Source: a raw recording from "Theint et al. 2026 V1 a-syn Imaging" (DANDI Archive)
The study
Lewy body dementias involve alpha-synuclein aggregates in cortical neurons and impaired visual perception. The authors inject primary visual cortex (V1) of Thy1-jRGECO1a mice with alpha-synuclein pre-formed fibrils, which seed aggregates, or a control solution, and image the awake mice through a cranial window over the following months.

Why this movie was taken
It is one of many recordings of spontaneous and visually evoked activity, not chosen for what it shows. Male mouse 123, awake and head-fixed before a black screen, 7 months after injection; the file does not say which injection. Two-photon imaging in upper-layer V1, 200 µm deep. jRGECO1a is a red calcium indicator that brightens in neurons and their processes when they fire; it does not report aggregates. Left: fluorescence, fixed contrast. Right: same field, dF/F above each pixel's 30th percentile in this clip, black 0% to white +60%, smoothed; faint flickering grain is photon noise. Excerpt of 600 of 3000 raw frames (10 Hz), 4 averaged per frame (0.4 s), 0 to 59.6 s. Pixels 1.1 µm, each panel about 410 µm wide. Rigidly aligned; depth motion and bleaching uncorrected. View may be rotated or mirrored.

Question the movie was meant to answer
What spontaneous activity occurs in this field, where and when, and does it differ between fibril-injected and control mice?

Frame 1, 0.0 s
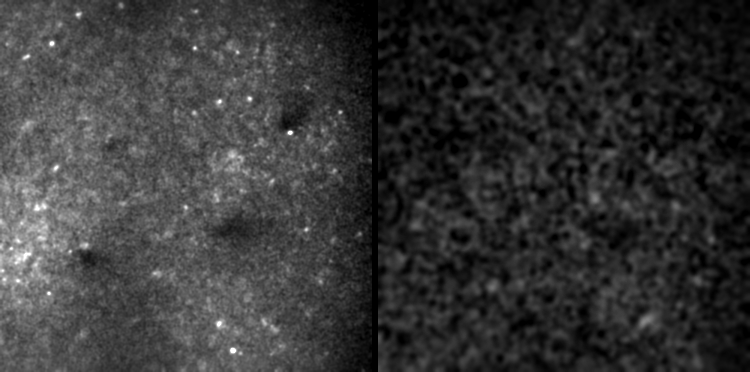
The field is a patch of awake mouse V1, probably layer 2/3, where pyramidal neurons lie in a mesh of dendrites and axons. In Thy1 lines, expression is mainly in excitatory projection neurons, so inhibitory cells and glia are probably mostly unseen here. When a neuron spikes, voltage-gated channels admit calcium, which binds jRGECO1a and brightens it. In layer 2/3 of V1 in Thy1-jRGECO1a lines the signal halves in roughly 110 to 180 ms (PMC6181368), so one 0.4 s frame can contain most of a brief burst. With only a black screen in view, any activity should come mainly from recurrent cortical, thalamic and arousal-related input. The recording asks whether seeded alpha-synuclein alters this activity; this mouse's injection is not given.

At this moment the neuropil is raised as a whole, while few cell bodies stand out. Diffuse fluorescence is about 7% above its baseline across most of the field, which fits calcium in many labelled axons and dendrites at once. The clearest local patch, a small elongated one in the close-up's lower corner, is only slightly above the grain. The compact bright puncta show no matching dF/F rise, and are probably jRGECO1a stored in lysosomes, as in other mice (PMC4846379), or lipofuscin; they cannot be read as aggregates. The dark patches are probably blood vessels or their shadows, which contain no indicator.

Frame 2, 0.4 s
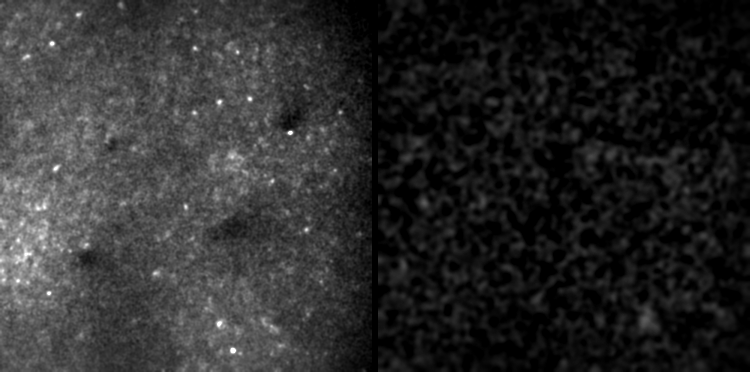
The shared neuropil signal subsides, and the patch of cortex settles closer to its baseline with no new cell active. Diffuse fluorescence falls from about 7% to 2% above baseline in this 0.4 s, and the weak patches near the centre fade with it. The elongated patch noted earlier leaves a dimmer glow at nearly the same site. A soma or dendrite clearing calcium through pumps and exchangers could fade this way, but a signal this weak does not establish that the cell fired.

A fall this fast is what jRGECO1a in these mice allows, because a half-decay of 110 to 180 ms (PMC6181368) leaves less than a quarter of a calcium signal after 0.4 s. The drop therefore fits shared input to many axons and dendrites ending. The vessel-like outlines change no more than photon noise predicts, so they give no sign that the tissue moved.

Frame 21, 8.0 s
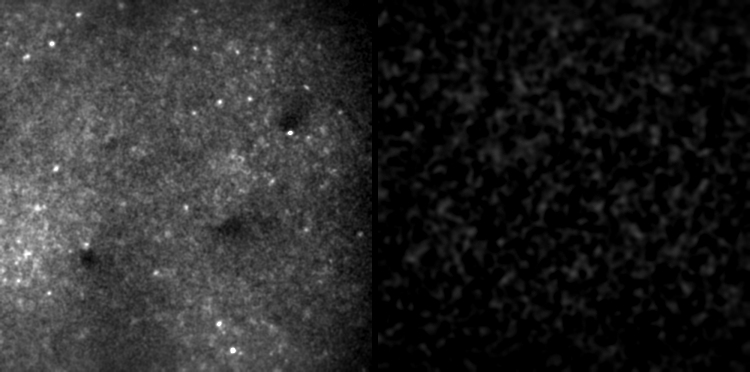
Single neurons fire sparsely while the neuropil drifts weakly as a whole. The strongest event is on the brighter side at 2.4 s, where a compact patch brightens, fades through 2.8 s, and is active again at 6.0 s. A soma-sized site between the two larger vessel-like shadows rises for one frame at 3.2 s, another site brightens at the lower border at 4.4 s, and a small spot appears near the dim lateral edge at 5.6 s. Each is brief, as one burst cleared by pumps and exchangers would be, and no cell stays active.

The neuropil follows its own course: the haze thins by about 3 s, returns weakly at about 4 and 5.6 s, and is low again by 7 s. A signal this diffuse, without many bright somata, could reflect axons and dendrites sharing slight changes in input, for example as arousal fluctuates. Sparse firing is usual in layer 2/3 of awake animals. The puncta and vessel-like shadows stay constant within photon noise, which argues against depth motion as the main cause. Sparse activity over 8 s says nothing about which injection this mouse received.

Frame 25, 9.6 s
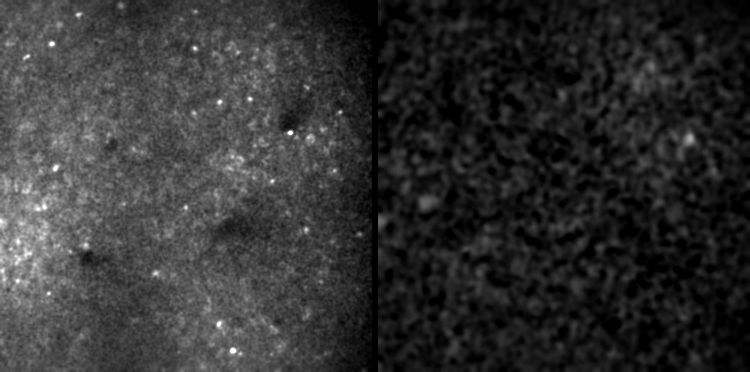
The patch shows several brief local calcium rises, and the neuropil joins at the end. On the brighter side a compact soma-sized spot rises by about a third at 8.4 s and leaves a dimmer signal at the same site at 8.8 s, as a burst followed by clearance would. A second site there brightens at 9.2 s and is dimmer at 9.6 s. By 9.6 s a rounded, soma-sized site beside the vessel-like shadow on the dim side has brightened by more than a third, around a small punctum that is always visible.

Neuropil fluorescence stays low from 8.0 to 9.2 s, then reaches about 5% above baseline at 9.6 s. One explanation is a rise in shared input that drives spikes in many labelled axons and carries one or a few pyramidal cells past threshold; jRGECO1a rises fast enough to fit within one 0.4 s frame. The cells of 8.4 and 9.2 s fired before this rise, so firing here does not need a visible field-wide input. A small punctum inside an active soma could be stored indicator, as jRGECO1a collects in lysosomes (PMC4846379).

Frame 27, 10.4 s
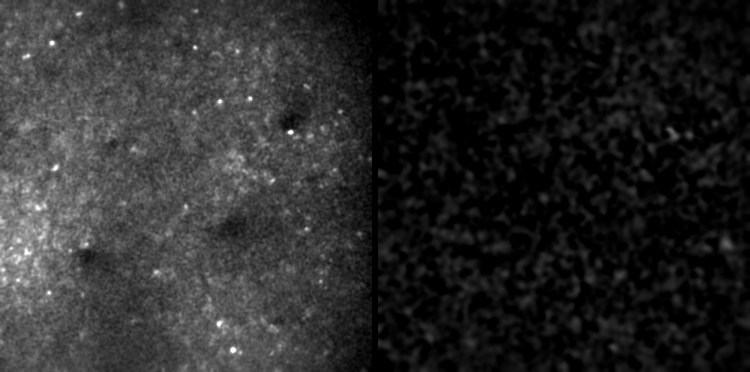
The neuropil returns towards silence while a new site becomes active near the dim lateral edge. The haze fades over two frames, from about 5% above baseline at 9.6 s to 4% at 10.0 s and 1% at 10.4 s, as a shared calcium signal subsiding would. The soma-sized spot beside the vessel-like shadow has lost nearly all its local signal by 10.0 s. Such a drop fits a brief burst, because jRGECO1a in Thy1 mice can halve in under 200 ms (PMC6181368). A weak hooked signal remains nearby at 10.4 s and may belong to other processes.

Near the lateral edge, a broad patch rises by close to half at 10.0 s and is still about a third above baseline at 10.4 s. Its persistence at one site, well above photon noise, fits calcium rising in a soma or in several overlapping dendrites, although no sharp cell body can be seen there.

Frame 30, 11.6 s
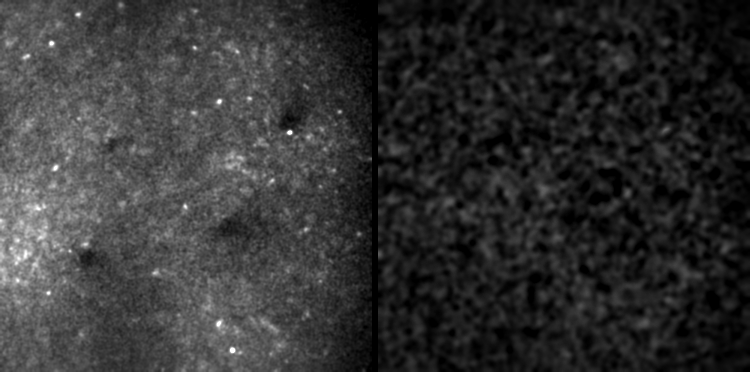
The neuropil first goes quiet, then brightens together across most of the patch, with no cell standing out strongly. The lateral site falls to about 15% above baseline at 10.8 s, completing a rise and fade in place over about three frames, which makes it a sound calcium transient; it rises weakly again at 11.6 s. Neuropil fluorescence stays low through 11.2 s, then climbs to nearly 6% above baseline within one 0.4 s frame, most visibly through the middle of the field and towards its brighter side.

A shared rise in firing among labelled axons, with calcium entering the dendrites they contact, could produce such a broad increase while most somata stay below spike threshold; a change in arousal is one possible source. This repeats the haze of 9.6 s, but without a comparable soma-sized spot. Stable puncta barely follow these rises, and the vessel-like shadows hold their shape within photon noise, so neither a change in laser power nor depth motion is a good explanation.

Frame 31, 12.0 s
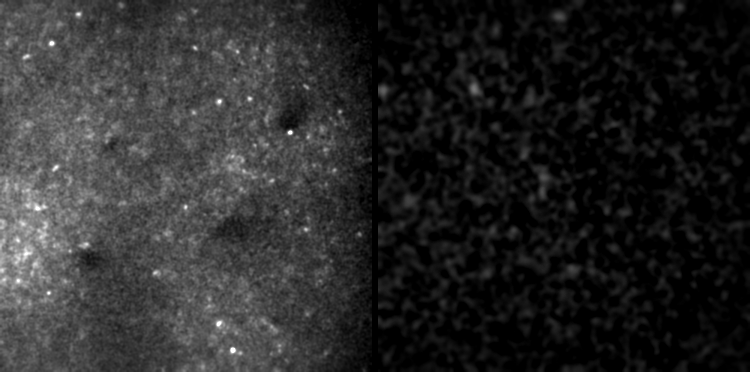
The neuropil falls from nearly 6% to about 1% above baseline within one 0.4 s frame, so the broad rise at 11.6 s was brief. Calcium can account for this, because jRGECO1a in Thy1 mice has a half-decay of 110 to 180 ms in layer 2/3 of V1 (PMC6181368) and should leave only a small residue after 0.4 s. A short volley in many axons and dendrites therefore fits, and the puncta and vessel-like shadows show no change beyond photon noise that would point to a depth shift.

Against the quieter background, a soma-sized spot appears on the brighter side, about 20% above its surroundings, with another at the upper border. Both exceed the grain clearly, so one or two neurons probably fire here just after the shared rise. Neither shows a sharp cell body in raw fluorescence, as expected if resting jRGECO1a is hardly brighter in somata than in the neuropil. A weaker elongated patch left of centre may be a dendrite but is close to the noise.

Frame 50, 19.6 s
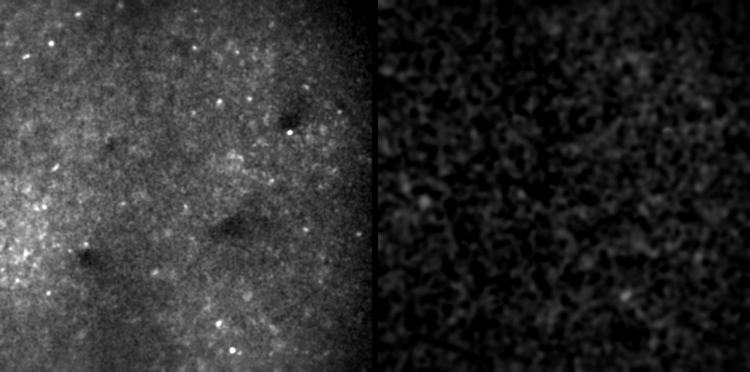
Several pyramidal-sized cells fire in turn, one of them repeatedly, under a weakly fluctuating neuropil. Beside the vessel-like shadow on the dim side, a weak rise at 13.2 s is followed by a bright soma-sized signal, over 40% above baseline, at both 14.0 and 14.4 s; it is gone by 14.8 s. Its centre matches the 9.6 s spot to within about 2 µm, so the same neuron has probably fired again, this time for longer. Tissue movement would not readily brighten the same soma without changing the stable puncta.

Near the upper border, a second cell is active at 15.2 and 15.6 s and again, weakly, at 17.2 s. At 18.0 s, as the neuropil rises to about 3%, several separate sites brighten together, the clearest near the lower border, where a faint rounded cell body can be seen; it dims at 18.4 s. Shared input could carry several cells past threshold. By 19.6 s the haze has risen again after a quieter second, with a spot on another rounded body near the lower border and a third among the brighter side's puncta.

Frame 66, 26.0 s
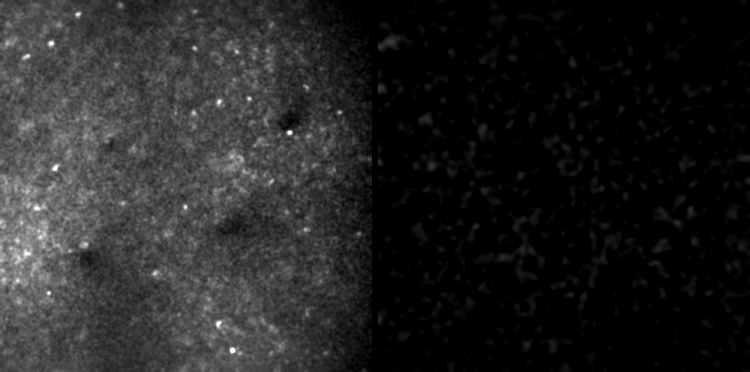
A single neuron on the brighter side fires strongly while the network around it is quiet, and several cells then fire together. At 21.2 s a ring-shaped soma among the brighter side's puncta rises to about 60% above baseline, the largest local signal so far, with neuropil fluorescence at its low baseline. The ring fits a pyramidal soma whose cytoplasm holds jRGECO1a around an indicator-poor nucleus. It keeps a weak remnant at 21.6 and 22.0 s and fires again, more weakly, at 22.8 s. The spot of 19.6 s lay at the same site, so this cell is intermittently active and the bright puncta beside it are not the source.

The neuropil brightens at 22.4 and 22.8 s, to about 5%, and is almost back by 23.2 s. In that window a cell near the upper border and one near the lower border also fire; the lower one peaks at 23.2 s and matches the 18.0 s site. Shared recurrent or arousal-related input that drives several pyramidal cells to spike would fit. Weaker, scattered events follow, and the patch is nearly silent by 26.0 s.

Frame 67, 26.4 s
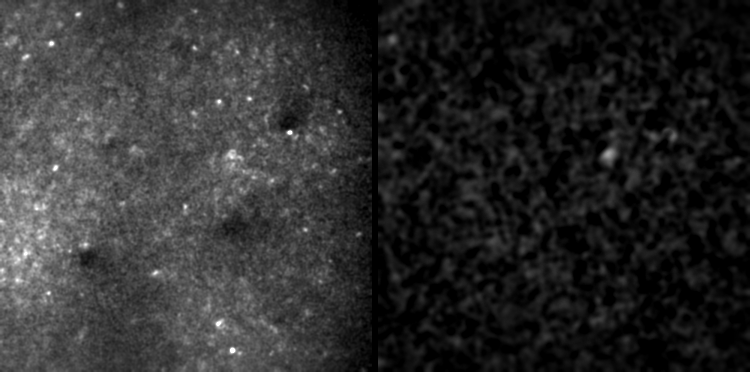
A pyramidal-sized cell fires as the neuropil rises again. Within one 0.4 s frame, a compact, roughly soma-sized dF/F spot appears between the two larger vessel-like shadows, where almost nothing rose at 26.0 s. Fluorescence there reaches nearly 40% above baseline, and the raw patch, already slightly brighter than its surroundings, brightens too. A pyramidal cell, or a thick dendrite, firing a brief burst could raise calcium this fast. The same site rose weakly at 3.2 s, so this is probably a second event in one cell.

Neuropil fluorescence climbs from its lowest level so far to about 3% above baseline at the same time, so the cell may be responding to a shared input that leaves most neighbours below threshold. Nearby shadows and puncta change no more than photon noise, which favours calcium over tissue movement. A small hooked signal beside the bright punctum bordering the dim-side shadow is weaker, and may be a process or a partly visible soma.

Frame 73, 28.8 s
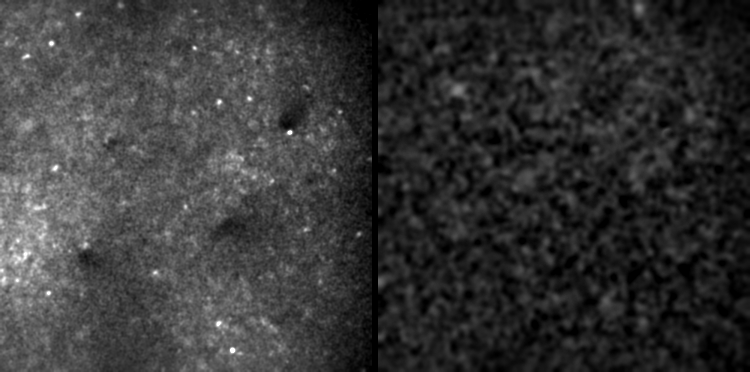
The central cell clears its signal in place, and the neuropil then brightens twice in about 1.5 s. The spot between the two larger vessel-like shadows falls from nearly 40% above baseline to about 17% at 26.8 s and 7% at 27.2 s, while the raw patch there also dims. That fits jRGECO1a decaying after a brief burst in one soma or dendrite.

At 27.6 s neuropil fluorescence rises within one frame to about 5%, then subsides through 3% at 28.0 s and 1% at 28.4 s. A fast rise with slower decay suits shared input to many axons and dendrites, with some of them still firing as it wanes. At 28.8 s a broader rise reaches about 7% over most of the field, as high as at the start. Two compact spots, one near the upper border and one on the brighter side, stand 30 to 40% above their baselines in the same frame, so at least two cells probably join this wave. The puncta and vessel-like shadows stay constant within noise, giving no support for a depth shift.

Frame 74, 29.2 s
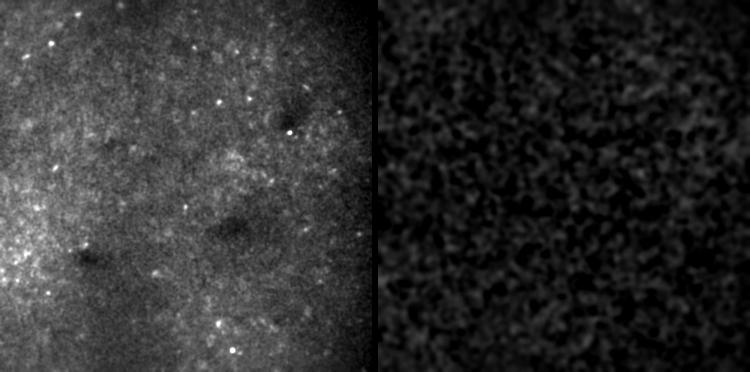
The neuropil signal halves within this 0.4 s frame but does not end: diffuse fluorescence falls from about 7% to between 3 and 4% above baseline. That is slower than the falls at 0.4 and 12.0 s. Since jRGECO1a in Thy1 mice can halve in under 200 ms (PMC6181368), calcium is probably still entering some axons and dendrites as the shared input wanes.

The cell near the upper border dims in place, from nearly 40% to about 20% above baseline, and the one on the brighter side falls from about 33% to 13%. Part of what remains is the raised neuropil around them, but a local signal still marks the upper-border site. Fading in place like this fits two neurons that fired in the wave and are clearing calcium. The vessel-like shadows and puncta do not change beyond photon noise, so a depth shift is not needed to explain either the rise or its fall.

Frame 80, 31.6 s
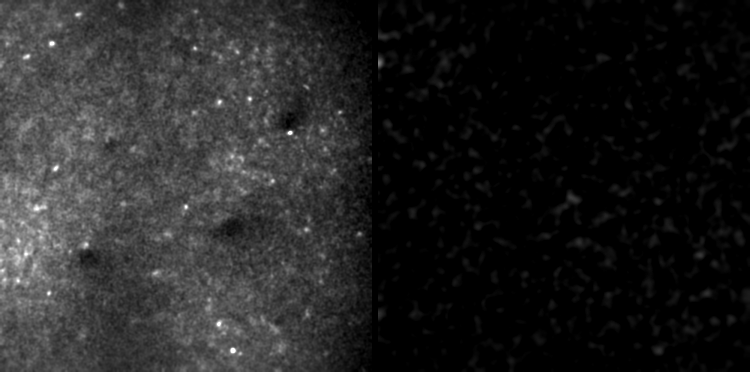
Individual neurons fire while the surrounding neuropil stays quiet. Near the central vessel-like shadow, fluorescence rises weakly at 30.4 s, peaks as a compact spot almost 30% above baseline at 30.8 s and fades near the same site through 31.2 and 31.6 s. Build-up over about two frames and slower clearance suit a few spikes in one soma or dendrite, although raw fluorescence shows no clear cell body. A second site near the lower border, on a faint rounded patch, is active from 30.8 to 31.2 s and dims by 31.6 s.

Two more sites rise at 31.2 s. One lies beyond the vessel-like shadow on the dim side. The other, among the brighter side's puncta, coincides with the ring-shaped soma of 21.2 s, so it is probably a weak new event in that cell. Haze still visible at 29.2 s clears by 29.6 s, so the 28.8 s rise took two frames to subside, as shared calcium input could. Neuropil fluorescence then stays flat and is very low by 31.6 s, so these cells do not need a visible field-wide input to fire.

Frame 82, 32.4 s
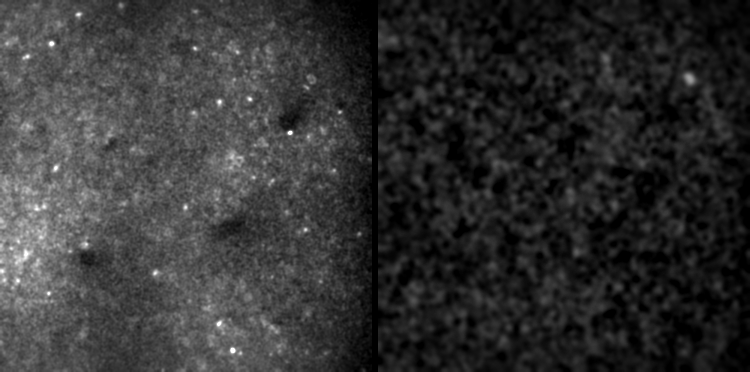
A cell body with recognisable anatomy now brightens, giving direct evidence that a single neuron is firing, as the neuropil rises across the patch. At 32.4 s raw fluorescence beyond the vessel-like shadow on the dim side shows a small ring, roughly 10 µm across, exactly where a compact dF/F spot appears; neither is evident at 32.0 s. A ring suits a pyramidal soma whose cytoplasm holds jRGECO1a around an indicator-poor nucleus, and a brief burst raises its fluorescence by about half within one frame. A weaker rise at the same site at 31.2 s suggests that this neuron had already fired once.

Neuropil fluorescence, below its usual baseline at 32.0 s, climbs to more than 5% above it in the same 0.4 s, so shared input may be driving this cell while most neighbours stay below threshold. The bright punctum beside the soma and the nearby shadow do not change beyond noise, which makes a resting soma coming into focus unlikely. The central spot from 30.8 s leaves only a faint trace at 32.0 s.

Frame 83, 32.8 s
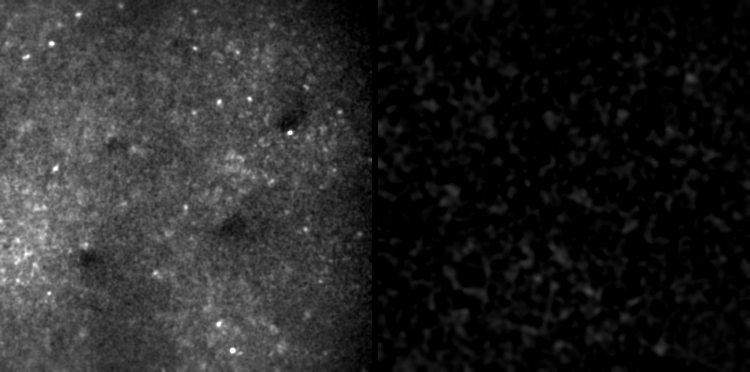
The ring-shaped neuron dims in place as it clears calcium, and the neuropil falls to baseline with it. At 32.8 s the soma's fluorescence has dropped from about 50% to 20% above baseline, a clear remnant at exactly the same site, where a faint rounded body can still be made out. A pyramidal cell pumping out calcium after a brief burst would fade like this. jRGECO1a at resting calcium can be too faint to show a soma against the neuropil, which explains why the ring appears only during firing.

The test set at 32.4 s is broadly passed. The bright punctum next to the soma keeps its place and brightness, and the vessel-like shadows vary no more than photon noise, so the soma did not need to leave focus to fade. The neuropil rise lasted a single frame, as at 11.6 s. With a half-decay of 110 to 180 ms (PMC6181368) a brief shared volley would do this, so the cell may still have fired as part of it.

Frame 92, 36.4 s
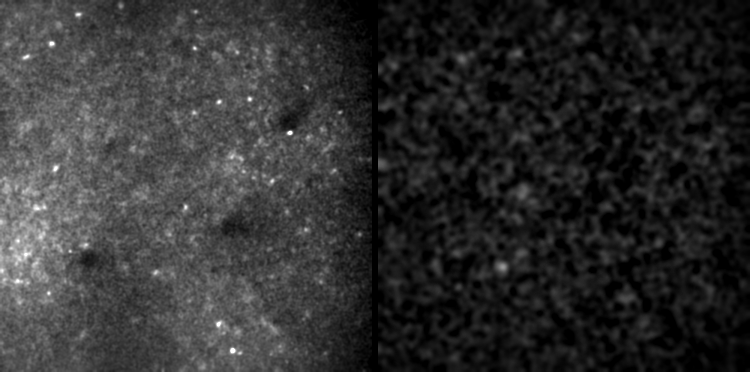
A few cells fire weakly in turn before the patch brightens broadly in a single 0.4 s frame. Neuropil fluorescence rises by 2 to 3% at 33.6 and 34.4 s and is low from 34.8 to 36.0 s. At 34.0 s the site near the dim lateral edge, active at 10.0 s, brightens again. At 35.6 s a compact spot appears between the brighter side's vessel-like shadow and the central one, with a faint rise at the ring-shaped soma among the brighter side's puncta. The dim-side ring of 32.4 s shows at most a weak signal at 34.4 s, so its main burst is over.

At 36.4 s haze reaches about 4% over most of the field. A compact soma-sized spot, roughly 40% above baseline, appears near but not at the 35.6 s site, and fainter patches lie nearer the centre and on the brighter side. Shared input that raises calcium in many processes and fires one or two cells would fit. The spot shows no sharp cell body in raw fluorescence, but it exceeds the grain clearly, and the shadows are steady within noise. A gradual fade in place would support calcium.

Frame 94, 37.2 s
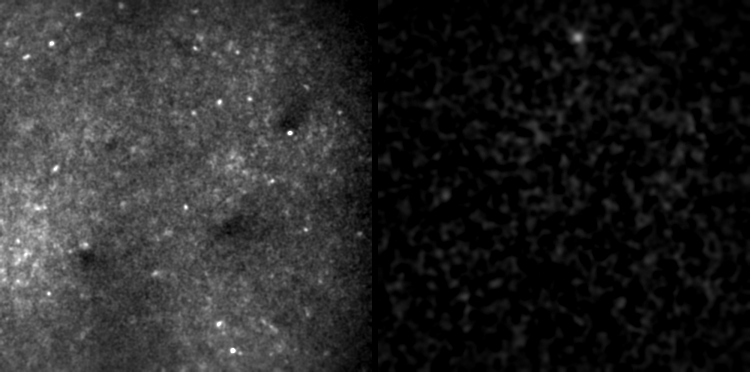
The neuropil falls quiet, and a different small neuron then fires on its own. By 36.8 s the broad haze has dropped from about 4% to 1% above baseline. The compact spot of 36.4 s has faded in place, from roughly 40% to 16%, leaving a remnant above its surroundings. A cell that fired in the shared wave and cleared calcium at the rate known for Thy1-jRGECO1a mice (PMC6181368) would look like this, so the case for one cell joining the wave is somewhat stronger.

At 37.2 s a compact, soma-sized spot appears near the upper border, almost 40% above baseline, and raw fluorescence brightens with it. The neuropil is at baseline, so this soma or dendrite fires a brief burst without a visible field-wide input. A fixed bright punctum lies about a cell-width away and stays distinct from it; the vessel-like shadows and puncta vary no more than photon noise, so local tissue movement is an unlikely cause.

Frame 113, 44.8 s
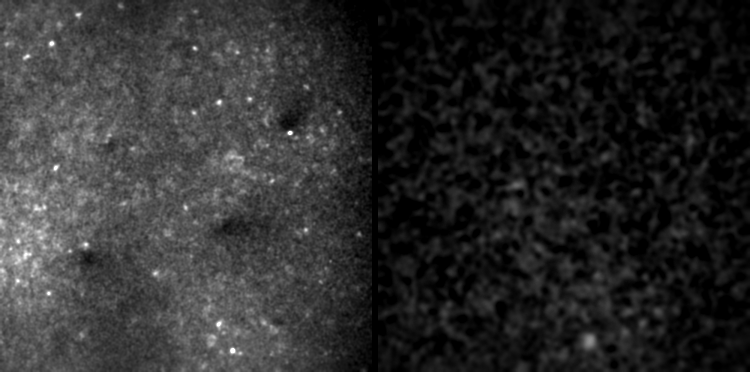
The patch stays sparsely active for about 7 s, then a regional neuropil rise accompanies one of the clearer firing somata. The upper-border spot of 37.2 s fades in place at 37.6 s and is gone by 38.0 s. Weak, separate events follow, on the brighter side at 38.8 s, at the rounded lower-border cell body of 18.0 and 23.2 s again at 41.6 s, and briefly between the two larger vessel-like shadows at 42.4 s. Neuropil fluorescence changes little over this stretch, apart from a rise of about 2% at 38.8 s, and is at its lowest at 44.0 s.

By 44.8 s haze has risen to about 3%, mainly through the middle and toward the lower border. There a soma-sized spot, more than a third above baseline, lies on a faint rounded body beside a stable bright punctum. A pyramidal soma bursting while nearby axons and dendrites share its input would fit. The cells of 22.8 and 30.8 s are separate neurons, tens of micrometres away; this soma itself showed only weaker rises, as at 16.8 s.

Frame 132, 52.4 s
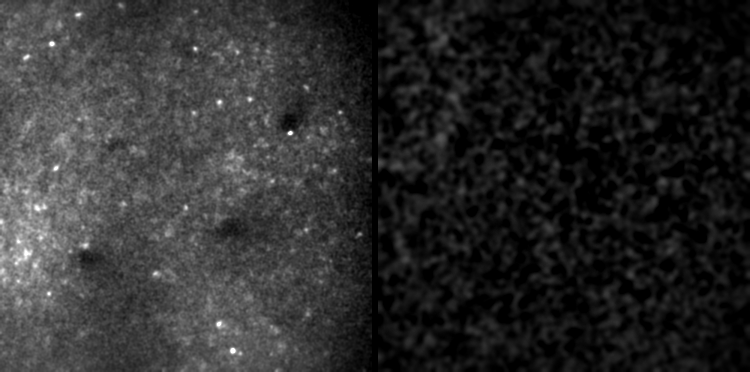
The lower-border soma clears its calcium, and other cells fire briefly as the neuropil rises and falls weakly. The soma is still about a third above baseline at 45.2 s, falls to roughly 13% at 45.6 s and is back by 46.0 s, while the two bright puncta beside it stay steady. That fits a burst lasting into a second frame, then clearance in place.

Beside the vessel-like shadow on the dim side, the cell of 9.6 and 14.0 s fires a third time at 47.6 s, again by more than a third, and fades through 48.0 s. Its position repeats to within about 2 µm, so one neuron is firing intermittently among quieter neighbours. The upper-border cell of 28.8 s is weakly active again at 49.6 s, and the rounded body near the lower border that rose at 19.6 s rises at 51.2 and 51.6 s. Neuropil fluorescence reaches 3 to 4% at 45.2, 47.2 and 51.6 s and falls to or below baseline between them, as fluctuating shared input could produce; it is weakly raised again at 52.4 s.

